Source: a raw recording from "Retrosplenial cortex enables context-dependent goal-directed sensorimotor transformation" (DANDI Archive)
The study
Thirsty head-fixed mice lick for water within 1 s of a 3 ms whisker deflection, rewarded in only one of two background noises, alternating every 20 trials; licking after a 10 ms tone is always rewarded. The authors ask how context changes cortical activity flow from sensation to movement.

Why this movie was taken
One of many control recordings in mice with a calcium-insensitive protein. Awake female mouse PB193 (P66; GFP, line inferred): changes reflect blood, movement or stray light, not calcium. One widefield panel shows left dorsal cortex through the skull; single cells are not resolved. Anterior right, lateral up, midline along the bottom; top right corner outside the brain. Grey is dF/F minus each pixel's 25th percentile, -2.6% (black) to +10.7% (white), without haemodynamic or motion correction here. Fifteen 100 Hz frames averaged per frame (0.15 s), 0.8 px smoothing, 0 to 29.85 s. Pixels 27.8 µm; enlarged 2x. Pink noise, whisker rewarded: whisker 2.9 s, lick about 3.8 s, water; tone 12.6 s, lick about 13.0 s, water; no-stimulus trial 24.5 s, no lick response. Other movements are not listed. The excerpt was not chosen for its content.

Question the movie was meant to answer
What brightness changes, if any, appear without a calcium indicator, where, and how do they relate in time to stimuli and licking?

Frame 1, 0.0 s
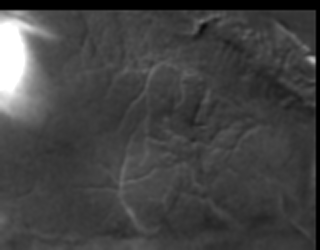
This is the left dorsal cortex of an awake, thirsty mouse, seen through the skull from the midline retrosplenial and motor areas out to lateral sensory cortex. In the task, a whisker deflection should excite barrel cortex, and activity then spreads to motor areas that drive licking when the context promises reward. Here the tissue carries GFP, which does not report calcium, so spiking cannot brighten it directly. Active neurons can still act through blood: arterioles dilate over about a second, and the added haemoglobin absorbs excitation and emitted light, usually dimming the fluorescence. Licking and posture can also shift the brain or change the stray light.

The mouse is now 2.9 s before the whisker stimulus, and most of the cortex sits close to its low baseline. Branching surface vessels stand out as slightly bright lines, so they probably absorb a little less than at their reference level, or lie slightly displaced; adjacent bright and dark edges toward the anterolateral margin favour some displacement there. The saturated patch at the posterolateral edge ignores vascular and areal borders and precedes any listed stimulus. It is more likely stray light or a moving body part than a cortical response, though one frame cannot decide.

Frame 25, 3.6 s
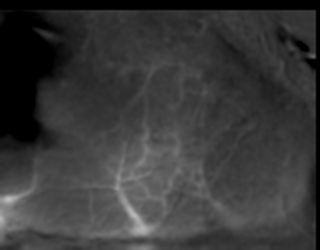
The mouse moves almost as soon as its whisker is deflected, on top of a slower vascular change that started earlier. After the initial pattern fades by 1.2 s, a web of medial branches brightens steadily from about 1.5 s to 3.0 s, with the tissue between them. The 2.9 s whisker deflection cannot have started this; more likely, spontaneous arteriolar narrowing or a fall in local blood volume is reducing haemoglobin absorption.

Within about 0.25 s of the deflection, the posterolateral patch jumps to saturation and the first faint displacement appears in anterior cortex. The posterior vein brightens from 3.15 s, and the trunk running to the midline, probably a vein, follows with the medial margin by 3.45 s, all before the detected lick. Startle, whisking or lick preparation could shift the brain and push blood out of these veins. In walking mice, large draining veins near the midline lose blood at movement onset, before cortical blood volume rises (PMC11931294). The patch drops below the black limit only at 3.6 s, after the veins have begun, so it is more likely a passing body part or stray light.

No discrete lateral spot appears in the expected barrel cortex, which fits GFP being blind to calcium. One trial cannot separate a whisker reaction from lick preparation.

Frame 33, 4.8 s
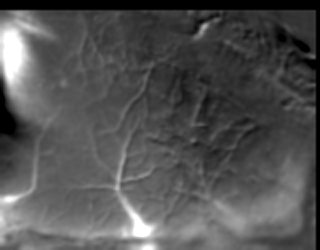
The mouse is now in the lick and reward period, and its cortex probably shifts or deforms slightly while its blood distribution changes. By 3.8 s, paired bright and dark edges are clear along vessels in anterior and lateral cortex; they grow and persist at 4.8 s, as a lasting displacement would produce. The trunk vein and its lateral tributaries brighten progressively to about 8% by 4.4 s, while the medial web loses contrast. Venous emptying could explain the trunk, but displacement contributes too.

A delayed dimming is also starting. Lateral cortex begins to darken from about 4.6 s, and by 4.8 s a shadow lies over its anterior part while the veins are still near their brightest. This is probably the first arteriolar dilation, about 1.7 s after the whisker deflection and 0.8 s after the lick.

The posterolateral patch flips from dark to bright by 4.1 s, back by 4.2 s and bright again by 4.8 s, too fast for blood flow and so most likely a moving body part. The vein ignores these flips.

The anteromedial margin, near frontal motor cortex, brightens by 3.8 s and stays bright. In GFP tissue this cannot report calcium, yet in an indicator mouse it could be mistaken for lick-related activity.

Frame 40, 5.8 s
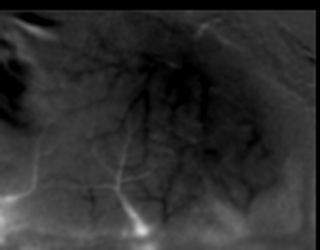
The cortical vessels are probably dilating in a delayed, activity-linked blood response, and this is the dimming that GFP would report. The shadow that began near 4.7 s reaches half its depth by 5.0 s, and a branching tree entering from the lateral side darkens over anterior and lateral cortex, with the tissue between. The lateral core is already near its darkest by 5.1 to 5.3 s; by 5.8 s, dark branches also reach the medial cortex, while the midline trunk stays bright though fading. That contrast suggests dilating arterioles, probably middle cerebral artery branches, beside a vein that has not yet filled.

Half-depth comes about 2 s after the whisker deflection and the first movement, and 1.2 s after the lick, a plausible haemodynamic lag. Its breadth suits movement, licking and arousal at least as well as a whisker response.

Separately, the paired edges at the anterolateral margin vanish between 5.6 and 5.8 s as the posterolateral patch goes dark, so the mouse probably changed posture and its brain settled back. The dimming began earlier and outlasts this, so displacement alone does not explain it.

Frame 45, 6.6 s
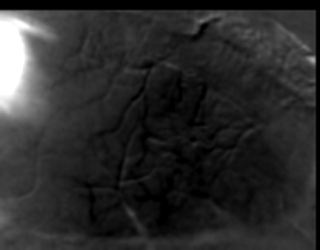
The brain probably swings back past its earlier position while cortical blood is still redistributing. From 6.3 s, paired bright and dark edges return along vessels in anterior cortex and at the anterolateral margin, sharpening by 6.6 s, but with bright and dark sides exchanged. The displacement is therefore now opposite to the one held through licking, as a rebound from a relaxed posture or a new movement would produce. The posterolateral patch is still dark at 6.3 s and saturates only by 6.6 s, so brain displacement and the body part share an episode but not an exact onset, loosening the link I drew at 5.8 s.

The midline trunk stays bright to 6.2 s, then loses its excess by 6.6 s, as do the posterior vein and the medial margin. Veins refilling downstream of dilated arterioles would do this, but a fall so fast, in step with the reversing displacement, more likely reflects venous pressure or displacement itself.

The dimming now reaches further into medial and frontal cortex, while the deepest lateral shadow eases. That fits a blood-volume increase spreading medially, though edges now obscure single vessels. No whisker or tone stimulus is listed here, so posture change, spontaneous movement or continued licking is the likelier driver.

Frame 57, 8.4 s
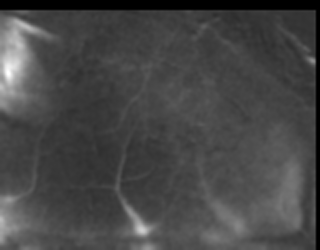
The dilated arterioles are probably narrowing again, after a brief moment when almost the whole cortex is at its dimmest. At 6.75 s the shadow covers lateral, medial and frontal tissue, and the midline trunk and sinus fall below their low reference level while the displacement is still reversed. Much of this lifts by 6.9 s, posterior cortex included, which is too fast for arterioles; displacement, focus or venous pressure must have deepened it.

The slower part recovers laterally first: by 7.2 s the dark branches persist mainly in medial cortex, where they fade to traces by 8.1 s and are gone by 8.4 s. This continues whether displacement edges are faint (7.2 s) or strong (7.5 to 7.8 s), so a vascular cause is favoured.

The veins follow a faster rhythm. The midline trunk, nearly invisible at 6.9 s, is bright by 7.4 to 7.5 s, faint at 8.1 s and bright again with its tributaries at 8.4 s; the posterior vein and frontal margin roughly follow. Such rapid reversals suggest pressure during movement or straining pushes blood out of veins, and weaken my 6.6 s idea of downstream refilling. Few paired edges accompany the bright veins at 7.4 and 8.4 s, so sideways displacement alone is unlikely, though a focus shift remains possible. The posterolateral patch weakens at 8.4 s as the veins brighten, again separating the two.

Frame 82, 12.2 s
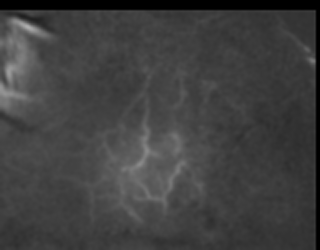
The mouse falls quiet and its medial arterioles probably narrow, so less haemoglobin absorbs light over the GFP tissue. The veins lose most of their excess brightness within one 0.15 s step after 8.4 s, as displacement edges briefly return, which ends the fast venous episode. A different, more tortuous and looping tree then emerges, entering from the lateral side. It brightens gradually to about 11.5 s, along with the tissue between its branches. From about 9 s displacement edges are almost absent and the posterolateral patch drifts only slowly, so a quiet mouse and a vascular cause fit best.

This could be an undershoot after the earlier dilation, a phase of spontaneous vasomotion, or simply the narrow calibre of a resting mouse: the low reference level does not show where resting calibre lies. The tree resembles the medial web that was bright near 3.0 s, but movement interrupted that phase, so the interval between them is not a free-running period. In awake mice, movement-driven dilations can be mistaken for vasomotion (PMC8802326).

By 12.2 s lateral and anterior tissue has dimmed again while the medial arterioles stay bright, and the patch has weakened. The tone at 12.6 s cannot have caused either change, so any tone response will sit on a moving baseline.

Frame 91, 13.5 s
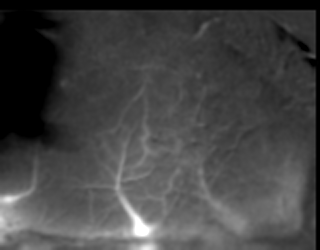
The mouse reacts to the tone with a movement that displaces the brain and probably empties its surface veins before the lick is detected. The cortex is almost unchanged as the tone starts at 12.6 s. By 12.75 s the midline trunk, the posterior vein and the medial margin have already brightened, the posterolateral patch has saturated and displacement edges begin along anterior vessels. This comes within about 0.3 s of the tone and before the lick near 13.0 s, and is too fast for arteriolar dilation.

The trunk then brightens to saturation by 13.5 s, most strongly where it meets the midline, and a frontal vein joins it. Brightening that grows toward the sinus fits venous blood being pushed out by straining or posture, though a focus shift remains possible. The posterolateral patch flips from bright to black between 13.35 and 13.5 s while the veins keep brightening, again separating the two.

The whisker trial had the same order: patch and brain movement first, veins next, lick last. A reaction shared by both trials, such as startle, arousal or preparing to lick, explains this better than either sense or the lick contact alone. The medial arterioles are fading by 13.5 s, perhaps the start of dilation.

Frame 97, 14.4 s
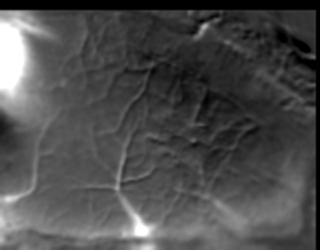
The mouse keeps moving after the tone and lick, and a new dilation of its lateral arterioles has probably begun. Displacement edges sharpen along lateral and anterior vessels by 13.7 s and persist to 14.4 s, so the brain seems to settle in a shifted position. The posterolateral patch brightens at the same step, partly restoring the posture link from 5.8 s, but then waxes and wanes between frames while the edges persist. That could be a rhythmic jaw or ear movement, sampled too slowly to identify.

From about 14.0 s, a broad shadow deepens in anterolateral cortex as the bright medial arterioles fade. Its spread between vessels favours added haemoglobin over displacement alone, though a focus change could contribute. The lateral core reaches half its fall about 1.1 s after the lick, as in the first trial, while the lag from the stimulus differs (about 1.5 versus 2.0 s), as does the lag from the first movement. With only two trials, this hints at licking, reward or the arousal around them as the driver.

The midline trunk stays bright, so the venous change outlasts its rapid onset.

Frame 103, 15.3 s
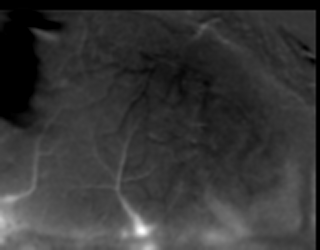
The lateral arterioles are now clearly dilated, and the brain is probably settling back as the mouse relaxes its posture. Displacement edges along lateral and anterior vessels fade from 14.7 s and are nearly gone by 15.2 s, while the dark branching tree and the shadow between its branches remain. One long branch beside the midline trunk's upper course turns from mostly bright to dark, so displacement had probably been masking its added haemoglobin.

The posterolateral patch darkens over the same steps, from its outer edge inward, repeating the pairing seen near 5.8 s and supporting a shared posture change. Much of the cortex also dims at 15.3 s, perhaps partly because less stray light reaches it.

The midline trunk stays bright near the sinus, but its tributaries fade, so venous emptying may be easing. The tree is clear about 2.3 s after this lick and 2.0 s after the first, but 2.7 and 2.9 s after the stimuli. These lags do not separate the drivers, which weakens my hint at 14.4 s.

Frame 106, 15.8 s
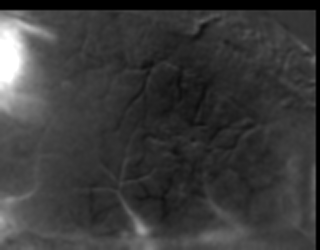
The brain swings back and past its earlier position while extra blood reaches the medial cortex, much as it did about 2.5 to 2.8 s after the first lick. Displacement edges are nearly absent at 15.5 s, return in anterior cortex at 15.6 s and line many vessels by 15.8 s, with bright and dark sides exchanged compared with the licking period. As at 6.6 s, this reversal follows a sustained shift, so it is more likely a rebound as posture relaxes than an unrelated movement. The posterolateral patch retreats from black to near neutral over the same steps and then saturates, so body part and brain again share an episode.

Between 15.5 and 15.6 s the midline trunk, posterior vein and medial margin lose much of their brightness together. The veins may be refilling as pressure falls with the changing posture; arteriolar inflow alone would hardly act in one step.

Meanwhile, branches flanking the trunk near the midline darken progressively from 15.5 s, before edges are strong, favouring dilation spreading medially as before. The lateral tree's sharp branches fade by 15.5 s while its shadow persists, so displacement or focus had exaggerated the dilation I read at 15.3 s.

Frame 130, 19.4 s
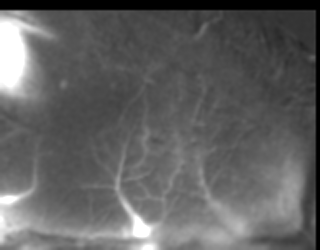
The medial arterioles finish dilating and then narrow again, while the veins empty briefly once and then strongly, with no listed stimulus. At 16.4 s, with few displacement edges, a sharp dark tree flanks the midline trunk, confirming added haemoglobin there. At 16.65 s the trunk, sinus, posterior vein and frontal margin flash bright and fade by 16.8 s, while the medial tree stays dark, so this is probably a short venous pressure change. The tree fades by 17.0 s as lateral branches brighten. The bright, tortuous tree then extends medially, and by 18.8 s includes branches beside the trunk that were dark at 16.4 s. This lateral-to-medial reversal over about 2 s favours vascular tone over displacement. It could be undershoot, vasomotion or a return to the narrow calibre of a quiet mouse.

The trunk's upper course turns dark from about 17.3 to 17.9 s, when it probably holds extra blood, but recovers by 18.1 s, so pressure or movement must contribute. At 19.2 s the posterolateral patch saturates, and one step later the trunk saturates near the sinus and the posterior and frontal veins and both margins brighten. This is more than 6 s after the tone, so neither sense is needed; spontaneous movement, straining or unlisted licking is likelier. The patch is also saturated at 17.6 s, when the trunk is dark, so it does not track venous filling.

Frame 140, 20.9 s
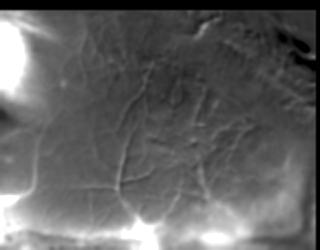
The mouse repeats the movement sequence seen in both licked trials, now without a listed stimulus or reward. The veins had brightened by 19.4 s, when displacement edges were still faint; the edges are clear along anterior and lateral vessels by 19.5 s, with the same bright and dark sides as during licking, and persist to 20.9 s. The brain therefore probably shifts the same way and stays shifted. The midline margin saturates more widely around the sinus while the trunk's lower course loses brightness, so venous emptying alone no longer explains the pattern; displacement or focus probably contributes.

The medial arterioles keep their excess brightness until about 20.6 s and then lose it to 20.9 s as a shadow deepens in lateral cortex, probably the start of dilation. The shadow begins about 1.3 s after the veins and edges appeared, a lag between those from movement onset in the two licked trials, which favours movement or arousal as the driver over whisker or tone, although unlisted licking remains possible.

The posterolateral patch stays saturated except at 20.1 s, when it turns partly black and the frontal midline margin dims briefly. The persistent edges argue for a passing body part or stray light over brain movement.

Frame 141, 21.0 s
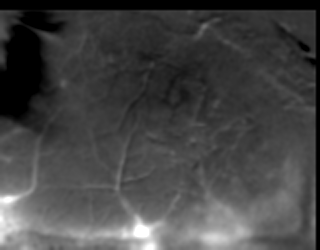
The mouse probably relaxes its posture again, letting the brain settle partway back while its lateral arterioles keep dilating. Within one 0.15 s step the posterolateral patch flips from saturated to black, and displacement edges soften at the anterolateral margin and along anterior vessels. This pairing resembles 5.8 and 15.3 s and favours a shared posture change, although the patch also turned black at 20.1 s while the edges persisted.

Much of the cortex dims in the same step, including tissue far from the patch, and the saturated midline margin shrinks around the sinus. That is too fast and widespread for arteriolar dilation alone, so less stray light, or a focus change, probably contributes. The trunk and posterior vein remain brighter than nearby tissue, so the veins have not clearly refilled.

Dark branches now stand out in lateral cortex, where the shadow was already deepening. They probably are dilating arterioles, made clearer as displacement eases, but one step cannot separate added haemoglobin from the general dimming.

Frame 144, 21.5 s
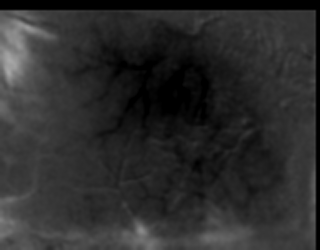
The lateral arterioles are now strongly dilated, so added haemoglobin absorbs more light over lateral and anterior cortex. The branching tree I called probable at 21.0 s darkens at every step to 21.5 s and its shadow spreads between branches until part of it reaches the display's lower limit. Posterior and retrosplenial cortex dim by a similar amount, about 1.5 to 3%, but from a brighter level and without such a tree. A brain-wide loss of light or change of focus, as the shifted posture ends, therefore adds to the dimming; the sharp branching pattern is the better evidence for dilation. The tree is clear about 2 s after the movement began near 19.4 s, close to its lag after both licks, yet no stimulus or reward is listed. Movement or arousal therefore looks sufficient, though unlisted licking remains possible. Fine dark branches beside the midline trunk suggest the medial spread is starting.

The veins lose brightness gradually until 21.3 s, then the trunk, posterior vein and midline margin drop together by 21.5 s as the anterolateral edges reverse. Relaxing posture probably lets veins refill, with displacement or focus contributing. The posterolateral patch turns bright at this step, so blackening is not a reliable sign of settling, as I had implied.

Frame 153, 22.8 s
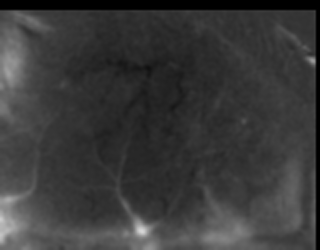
The lateral dilation peaks and spreads medially, then gives way to another fast venous change before the next trial. The shadow over lateral cortex is deepest at 21.6 to 21.9 s, as dark branches strengthen beside the midline. By 22.2 s the lateral shadow lifts while these medial branches stay sharp, repeating the lateral-to-medial order of earlier cycles, though with a lag of only a few tenths of a second, and favouring arteriolar tone. The fade to weak medial traces by 22.5 s is quicker than after the first lick, so a pressure or focus change may be adding to constriction and washout.

The midline trunk loses its brightness by 21.6 to 21.9 s, and a dark line follows its lower course at 22.2 s, probably the vein refilled, although a neighbouring arteriole could contribute. At 22.65 s the trunk, posterior and frontal veins and both margins brighten in one step, with displacement edges in the direction seen during licking. The edges are nearly gone by 22.8 s while the veins stay bright, so displacement alone does not explain them; renewed venous emptying from straining or movement fits better. No stimulus is listed here, so the no-stimulus trial at 24.5 s will not start from a resting baseline.

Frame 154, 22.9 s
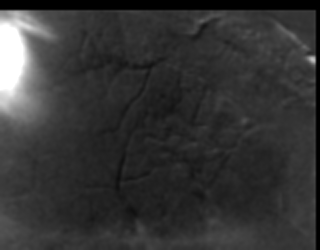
The mouse probably jerks or shifts posture, moving its brain and ending the brief venous episode within a single 0.15 s step. The midline trunk swings from bright to dark along its upper course, and one tributary also darkens, while the posterior vein nearly disappears and the midline and frontal margins lose most of their excess. Veins refilling as pressure drops could darken the trunk. However, bright and dark edges appear at the same step along lateral, anterior and frontal vessels, so displacement or a focus change must contribute and may dominate. This also makes the venous emptying I proposed at 22.8 s less secure.

The posterolateral patch saturates at the same moment, much as venous fading, new edges and a brightening patch clustered at 15.6 to 15.8 s. Lateral dark branches look sharper, but the tissue between them hardly dims, so this is probably not new dilation. The no-stimulus trial is still 1.6 s away, so the movement is spontaneous or an unlisted lick.

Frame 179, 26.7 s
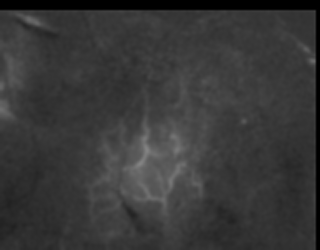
The mouse goes quiet and its medial arterioles probably constrict again, so less haemoglobin covers the GFP tissue. Displacement edges are largely gone by 23.6 s and the posterolateral patch has shrunk. The tortuous medial tree is then just visible, and brightens with the tissue between its branches to about 26.1 s. This rise starts before the 24.5 s no-stimulus trial and passes through it without a clear step in arterioles, veins or position, so neither stimulus nor lick response is needed.

The midline trunk's lower course stays dark, though fading late, as the arterioles brighten. Opposite signs in neighbouring vessels fit a filled vein beside narrowed arterioles. By 26.7 s anterolateral tissue has dimmed while outlying medial branches sharpen, the usual lateral-to-medial order.

Bright arterioles near 3, 11.5, 19 and now 26 s each go with a quiet mouse, and the first three phases ended in dilation within about 2 s of movement. Movement may therefore set their spacing, so this looks more like a return to narrow resting calibre than a regular vasomotion, which one recording cannot exclude. No clear lateral dilation follows the 22.9 s movement, so I overstated movement as sufficient; sustained movement, arousal or unlisted licking may be required.

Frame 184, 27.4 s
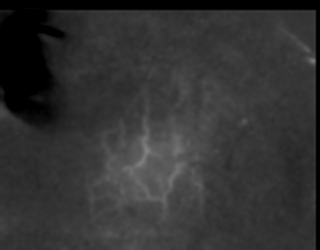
The veins empty and largely refill within about half a second while arteriolar tone stays nearly constant. The midline trunk's lower course, still dark at 26.9 s, is bright by 27.0 s, brightest near the sinus by 27.2 to 27.3 s, then near neutral at 27.4 s. The posteromedial margin and a venous branch anterior to the medial tree follow the same course. The tortuous medial tree keeps its position and most of its brightness, with few displacement edges, so brain movement or refocusing should have disturbed it too. This favours a brief venous pressure change from straining or movement, and makes the emptying I doubted at 22.9 s more plausible.

The posterolateral patch saturates at 27.0 s but is already dark in places by 27.3 s, with the trunk still bright, and black by 27.4 s. The two probably share a movement, yet differ in cause. No stimulus is listed here, so this looks spontaneous, although an unlisted lick is possible. Any following dilation has not yet appeared.

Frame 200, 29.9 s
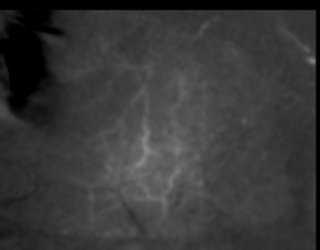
The mouse stays fairly quiet, and its medial arterioles relax only partly before probably constricting again, while the veins seem to hold or slowly gain blood. The tortuous tree and the tissue between its branches dim to about 28.2 to 28.7 s, then brighten through 29.9 s, with finer lateral branches joining. Lateral cortex moves the other way at first, brightening to about 28.3 s while the medial arterioles dim. The midline trunk's lower course remains a dark line, faint near 28.5 s and clearer from about 29.1 s, and the posterior vein darkens gradually over the last second, as filled veins beside narrowed arterioles would. These opposite signs and few displacement edges argue against movement or a general light change as the main cause. The final step, when the posterolateral patch recedes, may include a small shift.

No clear lateral dilation follows the brief 27.0 s venous episode, which supports the need for sustained movement, arousal or licking. The medial dip and recovery within about 2.5 s happens in a quiet mouse, so arteriolar tone also fluctuates without a large movement, and faster than the earlier cycles. Even without calcium reporting, blood alone can give structured changes unrelated to listed stimuli.

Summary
GFP does not report calcium, so this cortex shows spiking only indirectly, if at all. Haemoglobin absorbs light, so vessels dim when they fill and brighten when they empty; brain movement adds paired edges.

Three processes overlap. First, lateral arterioles, probably middle cerebral artery branches, appear to dilate from about 4.7, 14.0 and 20.6 s, and the dimming then includes medial branches until about 8, 17 and 22.5 s. Medial arterioles brighten when the mouse is quiet, near 3, 11.5, 19 and 26-29.9 s, probably by narrowing; movement ends the first three of these phases, so regular vasomotion is not shown.

Second, the midline trunk and other veins brighten within one or two tenths of a second, for example at 8.4, 12.75, 19.35, 22.65 and 27.0 s. They probably empty as straining or movement changes pressure, though displacement or focus contributes.

Third, edges mark probable brain shifts in one direction at about 3.6-5.8, 12.75-15.2 and 19.4-21.3 s, each followed by a brief reversal (6.6, 15.8, 21.6 s). The veins brighten and fade largely in step with these shifts. The posterolateral patch, most likely a body part or stray light, sometimes switches with them.

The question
The movie answers partly. Without a calcium indicator, brightness clearly changes: lateral cortex dims by 2 to 4% (21.5 s), medial arterioles brighten (29.9 s), and the trunk vein, midline and frontal margins brighten, near the sinus by 10% or more (19.5 s).

In both stimulus trials the first change comes within 0.3 s of the stimulus and before the lick: the patch jumps and the brain begins to shift at 3.0 s, the veins follow from 3.15 s, and all change by 12.75 s after the tone. Lateral dimming reaches half-depth about 1.1 s after each lick. A similar sequence occurs without listed events (19.2-21.9 s), and the no-stimulus trial has no step. No discrete barrel-cortex spot follows the whisker. In another recording from this mouse the veins again brightened just before the lick, and in a different GFP mouse two whisker deflections without licks gave no such step.

Movement, lick preparation or arousal therefore explains the pattern better than either sense. Because it starts so soon after a stimulus, it could imitate a sensory or premotor response in an indicator mouse. Two licked trials, unlisted movements and no motion trace prevent firm attribution, and clipping at -2.6% hides the dimming's full depth.

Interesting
1. Medial arterioles reach half their dimming 0.15-0.45 s after the lateral core, and medial tissue 0.3-1.2 s after, in three cycles. Dilation could travel along the arterial tree, or areas could activate in sequence. The order is moderately secure, since displacement and general light loss overlap it. Two-wavelength reflectance with arteriole diameter imaging would separate these.

2. Veins brighten most where the trunk meets the sinus, and at 27.0-27.4 s they do so while medial arterioles hardly change. In walking mice, large draining veins lose blood at movement onset, before cortical blood volume rises (PMC11931294), and intracranial pressure rises even before walking starts (PMC8802326), so blood may be squeezed out here too. I am moderately sure, since displacement and focus contribute. Abdominal muscle recordings, intracranial pressure and venous imaging would test it.

3. Lateral dilation follows the three shifts held for about 2 s, but not clearly the brief venous episodes at 16.65, 22.65-22.9 and 27.0 s. The vessels may need sustained movement or arousal, or may have been refractory after a dilation. Confidence is low, with few events; elsewhere even short twitches can drive blood-volume changes (PMC8802326). Face video, pupil tracking and a lick sensor over many bouts of different length and spacing could decide.

